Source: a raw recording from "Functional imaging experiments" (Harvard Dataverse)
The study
Two-photon imaging of one mushroom body output neuron type per fly (MBON03, MBON04 or MBON22) in 27 tethered Drosophila on an air-supported ball. Each fly has five 5-minute trials, labelled alone, before, during, after-1h and after-2h; in some experiments a freely moving second fly is introduced.

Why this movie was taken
It is one recording of many, the fifth and last trial (2 h after epoch 3) of an adult female inferred from its label to be single-housed and never given a second fly. Its first trial is the within-fly control. There is no timed stimulus, and walking is not shown. MBON03 (MBON-beta'2mp) neurites express GCaMP6s and tdTomato. Three panels show one field: top, GCaMP6s (green, calcium); middle, GCaMP6s dF/F, black (0 or less) to pale yellow (1 or more), relative to each pixel's 20th percentile, with dim pixels damped; bottom, tdTomato (magenta, calcium-insensitive). Single plane, 0.311 µm/pixel, orientation unknown; 300 frames 1.00 s apart, each the mean of 8 raw frames, so faster events are blurred. Frames are rigidly aligned on tdTomato and smoothed; edges may be filled by reflection. Focal drift, deformation and bleaching are uncorrected, so changes shared with tdTomato may not be calcium. The authors excluded the first minute because of possible effects of scanning onset.

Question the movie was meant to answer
Does the calcium signal in MBON03 neurites change over five minutes in a fly left alone, and if so when and where?

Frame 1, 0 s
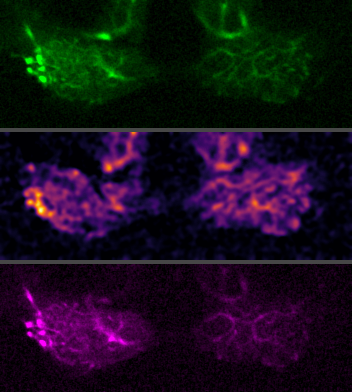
MBON03 carries mushroom body output. Known anatomy gives each cell dendrites in the β'2 compartment of the hemisphere opposite its cell body, a main axon to the crepine and superior medial protocerebrum beside them, and a minor axon across the midline (PMC4273437). Cholinergic Kenyon cells excite the dendrites, dopamine neurons can adjust those synapses with experience, and the glutamatergic output can bias approach or avoidance. Here two arbors of fine, interlaced neurites lie on either side of a dark gap, probably the two hemispheres. The left one includes a cluster of thick profiles joined to a stalk, possibly large branches cut in cross-section, and curved processes run beside both. A single plane cannot settle which are dendrites and which axon.

With no companion and no timed stimulus, the recording probes ongoing activity: input from Kenyon cells, internal state, or unseen walking could all move calcium.

At the outset, calcium appears moderately above each pixel's low baseline across both arbors and the curved processes, and dF/F is highest in the thick cluster. That cluster's tdTomato is also about a quarter above its own typical level, so its excess may be displacement rather than calcium. The curved processes show strong GCaMP6s but weak tdTomato; on the left, most of that weak signal is what leakage of GCaMP6s light would give, so the process probably carries little tdTomato. Scanning onset, focus or bleaching could contribute to the widespread elevation, so one frame cannot establish a spontaneous response.

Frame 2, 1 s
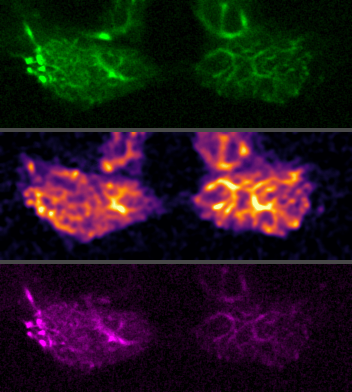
MBON03 calcium climbs in both arbors within one second, which fits a burst of firing or strong synaptic drive that GCaMP6s can report on this timescale. Mean GCaMP6s goes from about 40 to 80% above its low baseline in the left mesh and from about 75 to 160% in the right, most steeply along the larger curved branches of the right arbor and the oblique branch of the left, while the processes above them rise more modestly. The thick cluster gains only slightly in dF/F, from a level that was already high, and its GCaMP6s display is largely saturated, so it says little about where the event began.

tdTomato brightens by only a few percent, which favours calcium over a general gain in signal. However, the right-hand tdTomato loops change shape a little, so a small focal shift may exaggerate the rise in those branches. The bilateral timing suggests shared input, perhaps Kenyon cells or a change in arousal or walking. But the same fly begins each of its other four trials with a similar surge in the first seconds, so light or sound from scanning onset is a likelier trigger than spontaneous activity.

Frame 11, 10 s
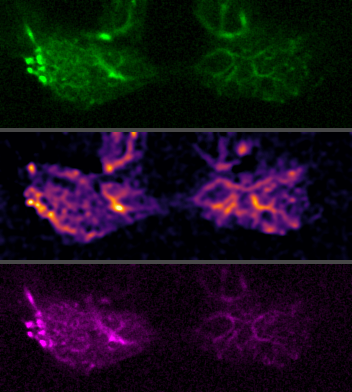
MBON03 calcium peaks one to two seconds after the previous note, at roughly twice its baseline on the left and three times on the right, then drains from both arbors through 10 s, as expected if a shared burst of drive eased and pumps and exchangers cleared the calcium. Both meshes fall together, and by 10 s are well below their 1 s level, while the thicker branches in each arbor stay highest. They may clear calcium more slowly because of their lower surface-to-volume ratio, be measured with less damping, or simply lie in better focus than in the baseline frames. The decline probably outlasts GCaMP6s decay after a brief event, suggesting that firing tapered off.

The curved processes follow a different course: the left one dims while the arbors are still rising but is bright again from 6 s, and the right one fades by 5 s, recovers only slightly, and is low at 10 s. At 6 s tdTomato reveals a different stretch of right-hand branches, so the tissue moved or changed focus; the local flare there, including along the thick cluster, is not reliable calcium. Scanning onset remains the leading candidate for the trigger.

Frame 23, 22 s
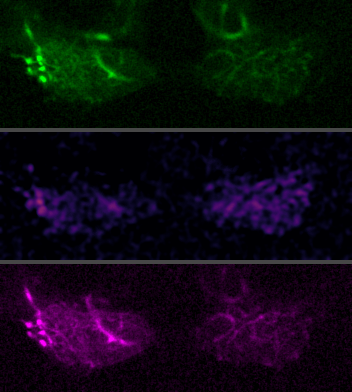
MBON03 calcium holds a raised plateau in the left arbor until about 14 s while the right arbor, still higher, declines more gradually; both then fall over the next few seconds, suggesting that drive lasted beyond the initial burst before easing. A slight shared recovery at 19-20 s, too brief to call a second response, precedes a low state at 22 s, with only weak dF/F left in both meshes and the thick cluster. tdTomato does not dim to match, so some of this loss is probably calcium clearance.

The final step is less secure because the imaged plane changes: tdTomato now shows a longer oblique branch on the left and a diagonal branch replacing the open fork on the right.

The left curved process stays bright until 15 s and fades by 17 s, whereas the right one is low for most of this time. By 22 s the left loop nearly disappears in GCaMP6s while its short bright segment remains, fitting movement out of plane as well as falling calcium. All of this lies within the authors' excluded first minute.

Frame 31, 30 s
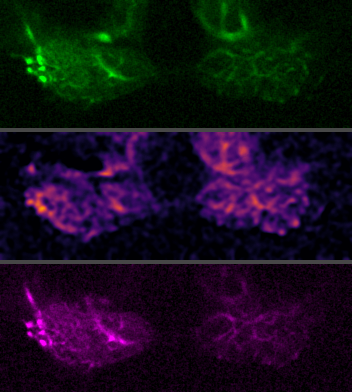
MBON03 calcium stays low in both arbors through 26 s, then rises again from 28 s and climbs a little further on the right at 30 s, consistent with a second bout of drive. Both meshes brighten in dF/F while tdTomato stays level or dims slightly, so a general gain in signal cannot explain it. This rise comes nearly half a minute into the recording, so scanning onset is a weaker explanation for it, although it still falls in the excluded minute. A change in Kenyon cell input, arousal or unseen walking could reach both sides together.

The curved processes rise with the arbors, from their floor at 27 s to well above it at 28 s, as they did in the first second of the opening burst, so calcium may be engaging more of the neuron. The left one's tdTomato is too faint to rule out refocusing.

Movement limits the detail. At 27 s the left mesh's interior darkens while its lower edge and thick cluster stay high, as tdTomato branches change shape. The oblique left branch remains shortened at 30 s, so local hotspots are less trustworthy than the broad bilateral rise.

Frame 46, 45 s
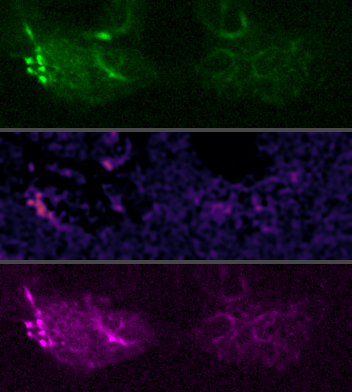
MBON03's second bout ends within a few seconds: the right arbor fades gradually from 30 s, the left stays high through 34 s, and both are low by 36-37 s. Drive probably stopped, leaving pumps and exchangers to clear the calcium, with no raised plateau like the first bout's. tdTomato does not show a matching dimming, so calcium loss is the better explanation. A weak rebound at 40 s, of similar fractional size on both sides though more visible in the left mesh, fades within a few seconds.

The curved processes peak with the bout at 31-32 s and fall by 35 s, but brighten again at 38 s, most on the left, while the arbors stay low. This weakens the suggestion that activity was simply engaging more of the neuron; they may have partly separate calcium control, or be moving through focus. By 45 s the right one sits well below its usual baseline although its tdTomato does not dim, favouring a real fall.

At 45 s much of the left mesh is also at its floor. The thick cluster alone stays clearly raised, but its flicker tempers confidence, and the faint haze that appears from 38 s extends into the gap and into tdTomato, so it is not neurite calcium.

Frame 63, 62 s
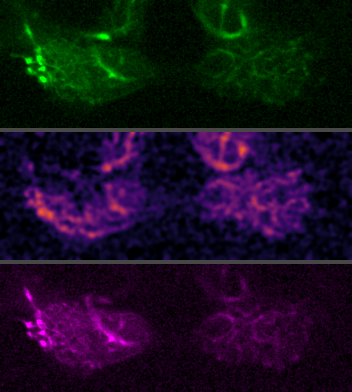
MBON03 enters a third bout of raised calcium after about a quarter-minute of relative quiet. Weak, diffuse swells at 51-56 s, clearer in the right arbor, subside by 59 s. By 62 s, both meshes and the curved processes on both sides have risen sharply, probably under renewed shared drive. tdTomato does not brighten and its main branches resemble those at 45 s, while haze in the gap darkens, so a general gain in signal or simple refocusing is unlikely. This onset falls just after the excluded first minute, making it the best candidate yet for spontaneous activity.

The curved processes, at their floor during the weak swells, now rise with the arbors. That revives coupling within one neuron: perhaps weak input stays local in dendrites while stronger firing spreads further, though tissue movement clouds the swells. In the left mesh, the lower rim and thick cluster rise most, but both were already raised at 59 s, so this is not evidence of where the bout began.

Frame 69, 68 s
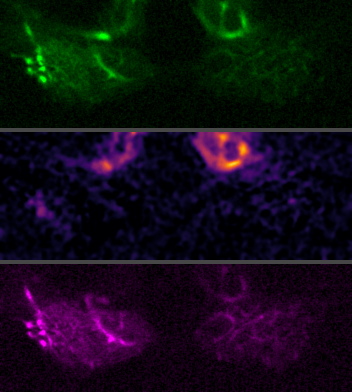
MBON03's third bout is short: calcium drains from both arbors together from 63 s and reaches the floor across nearly all of the mesh by 66 s, as expected if shared drive stopped and clearance took over. The thick cluster and oblique left branch fade last. tdTomato shows much the same branches at 66-67 s as at 62 s without comparable dimming, so this is probably a real calcium loss.

The curved processes do the opposite, staying raised on both sides as the arbors empty; the right one climbs further by 67-68 s. Its rounder tdTomato outline at 68 s makes that final gain less secure, but the divergence was already clear beforehand. This weakens the coupling I revived at 62 s, since shared firing alone cannot explain it. The processes may be a compartment with separate input or slower calcium handling, or another cell type labelled by the driver, a guess that would also fit their strong GCaMP6s and weak tdTomato.

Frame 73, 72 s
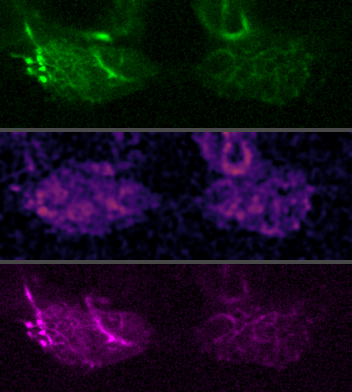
MBON03 calcium begins refilling both arbors only a few seconds after they emptied, this time as a gradual climb over 69-72 s, which suggests drive returning progressively rather than in a sharp burst. The left mesh looks first, at 69 s, but the dimmer right mesh begins to gain at the same second and by 72 s has risen by the larger fraction, so there is no clear lead. By 72 s the rise is moderate and spread through both meshes. tdTomato shows no comparable brightening, so calcium is the better explanation, although some right-hand branches look slightly sharper.

The curved processes meanwhile decline on both sides, the right one from a peak at 69 s to about half that rise by 72 s, again opposing the arbors. Slow clearance alone cannot explain their earlier late climb, so separate input or a different labelled cell remains plausible; suppression between the two is only a guess. The right process's tdTomato outline also looks less complete by 72 s, but its loss is about what leakage of the falling GCaMP6s signal would give, so this is probably a real calcium fall.

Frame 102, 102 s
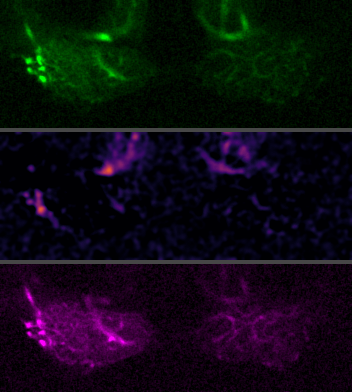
MBON03's fourth rise builds into a bout that the two arbors share unequally, then drains in stages over about half a minute. The right mesh peaks at 72 s, while the left keeps filling to a higher peak at 75 s, about 43% above its low baseline, as the right is already falling. By 78 s both have dropped. The right alone refills at 81 s, both are moderately raised from 85 to 90 s, and after a dip near 94 s a small bilateral rise at 98 s gives way to the floor across nearly all the mesh by 102 s. The tdTomato mesh persists at 102 s, so the loss is probably largely calcium, although the oblique left branch looks softer and defocus may contribute.

The alternation between sides suggests partly separate drive. The right-sided elevations at 82 and 91 s do coincide with a longer oblique left branch in tdTomato, but the right tdTomato mesh brightens far less than its GCaMP6s, so a shift of depth is unlikely to explain all of it.

The left curved process shows its loop at 77, 86 and 102 s but loses much of it at 91 s. Its tdTomato is too faint to separate focus from calcium. The thick cluster's edge-like residual signal at 102 s is similarly doubtful.

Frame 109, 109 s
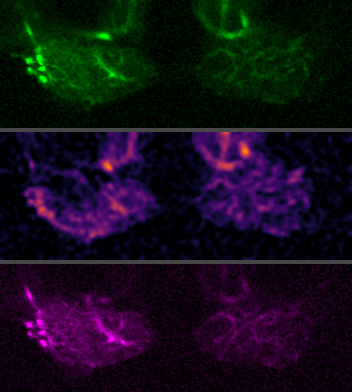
MBON03 begins another rise after several seconds with both arbors near their floor. Drive probably returns abruptly: at 107 s both meshes are still quiet, at 108 s the thick cluster and lower rim of the left mesh lift with only a faint gain on the right, and by 109 s calcium is moderately raised across most of both. tdTomato does not brighten, and its main branches at 109 s closely match those at 102 s, when the arbors were empty, so this contrast is good evidence for calcium. The upper interior of the left mesh lags, which could reflect uneven input or a depth-biased baseline.

The curved processes fade by 105 s, then rise with the arbors, already clear on both sides at 108 s. This again favours shared drive at bout onset, as at 62 s, over consistent opposition. Their apparent lead is uncertain, because tdTomato shows a longer oblique left branch from 103 to 108 s, so the plane shifted during the quiet spell.

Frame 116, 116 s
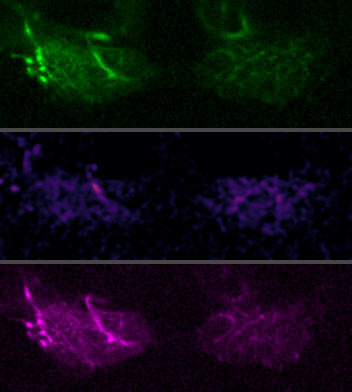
MBON03's latest bout lasts about seven seconds before calcium drains from both arbors, consistent with shared drive easing and clearance taking over. Both meshes stay raised through 110 s, dip at 111 s and peak at 112-113 s, the right by the larger fraction. The left then weakens by 115 s, while the right holds a second or two longer and is falling at 116 s. tdTomato branches look much alike from 114 to 116 s and do not dim comparably, so this final decline is probably real calcium loss.

The right side's longer hold again accompanies the longer oblique left branch, but it survives when right-mesh GCaMP6s is taken relative to its own tdTomato, so somewhat later withdrawal of drive on that side is plausible. The hotspot along that branch sits where tdTomato has newly come into view, so it is probably displacement.

The curved processes do the opposite of the arbors: still high at 111 s, they vanish in dF/F by 113 s, as the meshes peak, and sink further by 116 s. Their faint tdTomato weakens too, but on the right only by what GCaMP6s leakage would give, so that fall is probably calcium rather than defocus.

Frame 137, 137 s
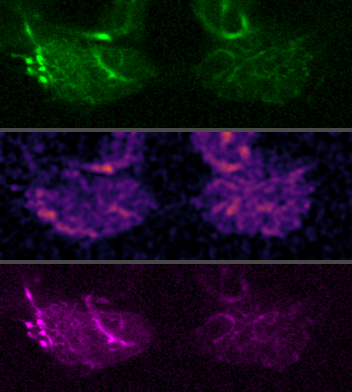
MBON03 falls silent in both arbors, then fires one of its strongest bouts since the opening minute. The left mesh is at its floor by 119-120 s and the right by about 121 s; a weak, mainly right-sided swell follows at 124-127 s. Calcium then rises abruptly in both at 130 s and peaks at 131-132 s, about 46% above low baseline on the left and 55% on the right, sags at 133 s, and is raised again through both meshes at 137 s. Shared drive probably returned sharply and then in waves. With the long oblique left branch in view at both times, the meshes are far fuller at 130-132 s than at 119 s, and tdTomato brightens by only a few percent, so this is probably real calcium.

The curved processes again take another course. They climb from 120 s to a peak at 127 s while the left mesh is near its floor, sink to their own floor by 132-133 s as the arbors are raised, and return with them at 136-137 s. Focus may contribute on the left, but the right one's tdTomato, allowing for GCaMP6s leakage, barely changes, so the swing there is probably calcium. The thick cluster and lower left rim flare at 123 and 127 s too, and there displacement is the safer reading.

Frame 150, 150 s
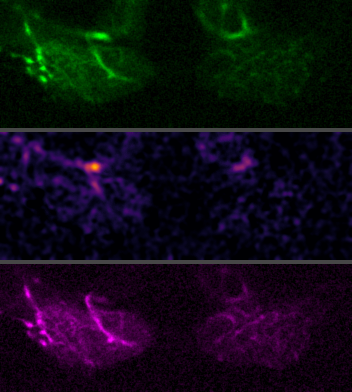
MBON03's raised period breaks up after 137 s, and its calcium then drains from both arbors between 146 and 148 s, probably because shared drive stopped and clearance took over. The left mesh drops first, by 139 s, while the right stays moderately raised through 141 s. The left then recovers to a high at 146 s as the right weakens. By 148 s the right mesh is near its floor and the left keeps only a faint residue, still present at 150 s. The long oblique left branch is in tdTomato view at both 141 and 150 s, yet both meshes are emptier at 150 s, favouring real calcium loss.

The right arbor's near-silence in that depth state shows that depth alone does not dictate its elevation. From 137 to 146 s, with roughly similar tdTomato branches, the left gains while the right loses, so unequal drive to the two sides is possible. The remaining hotspot where the left process meets the newly extended branch is probably displacement.

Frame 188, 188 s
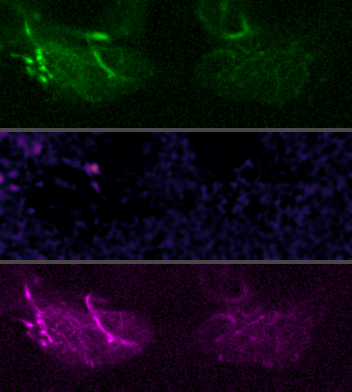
MBON03 keeps producing modest bouts, separated by returns to its floor. Calcium lifts in both meshes at 153 s and is modestly raised, most visibly on the left, at 156-158 s. At 162-163 s the right is clearly the stronger side, and both are at their floor by 167-169 s. A brief, weak rise at 173 s is followed by a stronger bilateral bout from 178 to 181 s, about 27% above low baseline on the left and 41% on the right, before both meshes empty by 182 s and stay low through 188 s. tdTomato changes by only a few percent and returns to similar views in raised and empty frames, such as 180 and 188 s, so calcium entry and clearance fit best. Drive probably arrived on both sides together at 180 s and unequally at 162 s. Bleaching may lower the late floor slightly, and the faint haze in the gap is not neurite calcium.

The curved processes are raised from 153 to 163 s, fade by 169 s, and brighten again from 170 s over mostly empty meshes. They then drop to their floor exactly as the arbors fill at 179-181 s, rise at 183-185 s over empty meshes, and fall again by 188 s. The right one's tdTomato hardly changes, so separate input, or another labelled cell type, is a more plausible reason than depth.

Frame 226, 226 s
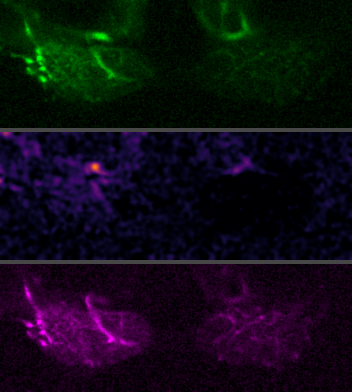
MBON03 stays mostly quiet, interrupted by one right-sided bout and one weaker rise shared by both arbors. From 194 to 200 s the right mesh fills, peaking at 195 s about 53% above its low baseline, while the left barely changes, so drive probably reached the two arbors very unequally. By 201 s the right has largely emptied and the left holds a faint elevation, and both are near their floor by 204-207 s. tdTomato branches look broadly similar across those times, so the right-sided fall is probably calcium clearance. From 212 to 217 s both meshes rise by a similar fraction, about 20%; the left looks stronger mainly because dF/F is damped in the dimmer right mesh. Both are low again at 220 s. By 226 s the right mesh sits below its usual floor while the left keeps a faint rise, though slow bleaching may contribute.

The curved processes are already bright at 191-193 s, before the right mesh fills, dip while it is still full, and are bright again at 200-202 s as it empties, which fits separate input better than slower clearance. The hotspot at the top of the oblique left branch tends to return whenever that hooked end is in view, so it is probably displacement.

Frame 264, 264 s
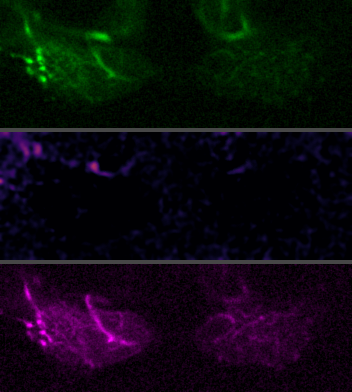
MBON03 remains mostly quiet, broken by several brief rises. Calcium lifts in the left arbor alone at 228-231 s, about 30% above low baseline, with the right near its floor, and the left is modestly raised again at 234-237 s. A marked depth shift then accompanies low signal from 239 to 244 s, when tdTomato changes shape strongly, so that trough is hard to read. Both arbors rise at 246-247 s and again at 251-252 s, by similar fractions on the two sides, with a near-complete fall between at 249-250 s; both are below their usual floor from 257 s through 264 s. tdTomato shows no matching rise and fall across the two bilateral rises, so calcium entry and clearance fit best. They also show that bleaching has not abolished responsiveness, though it may deepen the late floor. In a similar plane, left-mesh GCaMP6s is dimmer at 264 s than at 226 s while tdTomato changes little.

The curved processes keep their own course: the right one is at its floor during the left-sided rise at 229-230 s, and both peak at 255 s, after the arbors have emptied, and are still raised at 258 s before fading by 259-261 s. The hotspot beside the hooked branch end still probably reflects displacement.

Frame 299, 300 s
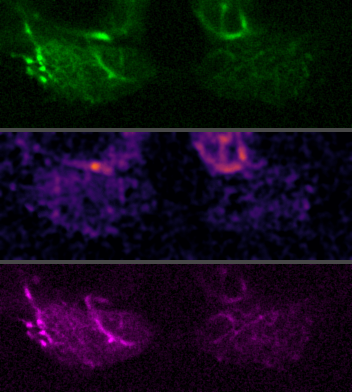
MBON03's arbors stay near their floor for about another 25 seconds, apart from a faint right-sided swell near 274 s, making this the longest quiet spell of the recording. Calcium then returns weakly, first on the left at 289-291 s and on both sides at 294 s, sags at 296-298 s, most on the right, and is modestly raised on both by 300 s, probably because shared drive resumed in steps. The main tdTomato branches at 300 s resemble those at 264 s and are little brighter, yet GCaMP6s is higher through both meshes, so this is probably real calcium. The quiet spell was therefore not simply bleaching.

The curved processes brighten on both sides at 266-268 s and again at 277-281 s over empty meshes, collapse by 287 s apart from the left hotspot, and rise again from 289 s with the arbors. Their climbs follow no arbor bout, so separate input or another labelled cell type fits better than slow clearance. The collapse coincides with a depth shift, so focus may deepen it, and diffuse signal inside the right loop may be out-of-focus.

Over the five minutes, bouts recur throughout and are often bilateral, but they are generally smaller after about 180 s. Without walking data, their cause stays open.

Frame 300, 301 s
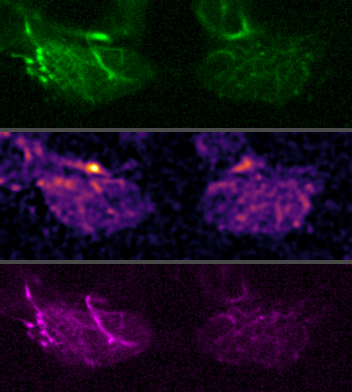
MBON03 ends the recording with calcium climbing in both arbors, probably because the resumed drive strengthened sharply. Within one second GCaMP6s goes from about 20 to 40% above its low baseline in the left mesh, most along its upper edge in dF/F, and from about 20 to 60% through the whole right mesh, the right arbor's highest value since the first minute. GCaMP6s brightens in the fine neurites while tdTomato does so much less, favouring calcium entry over a general gain in signal.

The tissue also shifts depth: in tdTomato the right diagonal branch disappears, a thin side branch appears beside the left oblique one, and the thick cluster changes shape. That makes the size of the rise and its local hotspots uncertain. The right curved process loses much of its loop and keeps a bright corner, but its tdTomato outline changes similarly, so this is probably displacement rather than calcium clearance.

A strong bilateral rise therefore probably remains possible at the end of a quieter stretch. With the movie ending here, its duration and cause stay unknown.

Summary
MBON03 carries mushroom body output. From other work, Kenyon cells excite its β'2 dendrites, dopamine adjusts those synapses, and its glutamatergic axon can bias approach or avoidance. Here two neurite arbors, probably one per hemisphere, repeatedly gained and lost calcium without a timed stimulus. A large bilateral surge peaked at 2-3 s and declined until about 22 s, and a second bout ran from 28 to 34 s. After the excluded minute, further rises came at about 62, 69-76, 81-90, 98, 109-115, 130-146, 153-163 and 178-181 s, most decaying within seconds as drive presumably stopped and calcium was cleared. Later rises were mostly smaller: 194-200 s (right only), 212-217 s, 228-231 s (left only), 234-237 s (mostly left), 246-247 s and 251-252 s. The arbors were then near their floor for about half a minute, until 289 s, and rising strongly on both sides at 301 s. The curved processes often followed another course. The imaged depth also shifted repeatedly.

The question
Yes: MBON03 calcium changes in this lone fly, in both arbors and throughout the five minutes, but the movie answers only partly. tdTomato in the meshes varies far less than GCaMP6s, much of its small covariation looks like leakage of GCaMP6s light, and once that is allowed for, shifts in tdTomato structure predict almost none of the mesh signal after 60 s. The opening surge is probably tied to scanning onset, since this fly's other four trials begin with a similar one; later bouts are less easily explained that way. Fine location is less certain, because branches enter and leave the plane, so hotspots and the thick cluster are unreliable. Bleaching may deepen the late floor, but the final rise argues against lost responsiveness. This fly's first trial also shows unprompted rises, some larger, so bouts are not peculiar to the last trial. The movie cannot show their cause, or what two hours or isolation contributed; that needs walking data and other flies.

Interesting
First, the curved processes rise over empty arbors (66-68, 183-185, 266-281 s) and drop as the arbors fill (113, 131-133, 179-181 s). The right one's tdTomato barely changes in most of these swings, so I am fairly sure the divergence is real and unsure of its cause. They may receive separate input, or belong to another cell type: one MBON03 driver also labels MBON-γ5β'2a and MBON-β'2mp_bilateral with some reporters (PMC4273437), but which driver was used here is not stated. In this fly's other trials the same processes follow the arbors much more closely (correlations about 0.6-0.9, against 0.2 here), so the decoupling may depend on state or plane. Single-cell labelling with volumetric imaging would test it.

Second, the two arbors sometimes differ (75-81, 137-146, 194-200 and 228-231 s), so drive to the hemispheres may be partly independent. My confidence is moderate. Fast volumetric imaging of both sides, with recorded turning, could show whether the asymmetry is tied to steering.

Third, bouts are smaller, though not clearly rarer, after about 180 s, then return strongly. This could reflect changing arousal or walking, with some bleaching; with one fly, I have low confidence in a trend. Longer recordings with ball tracking, plus silencing of Kenyon cells or dopamine neurons, could separate state from local input.

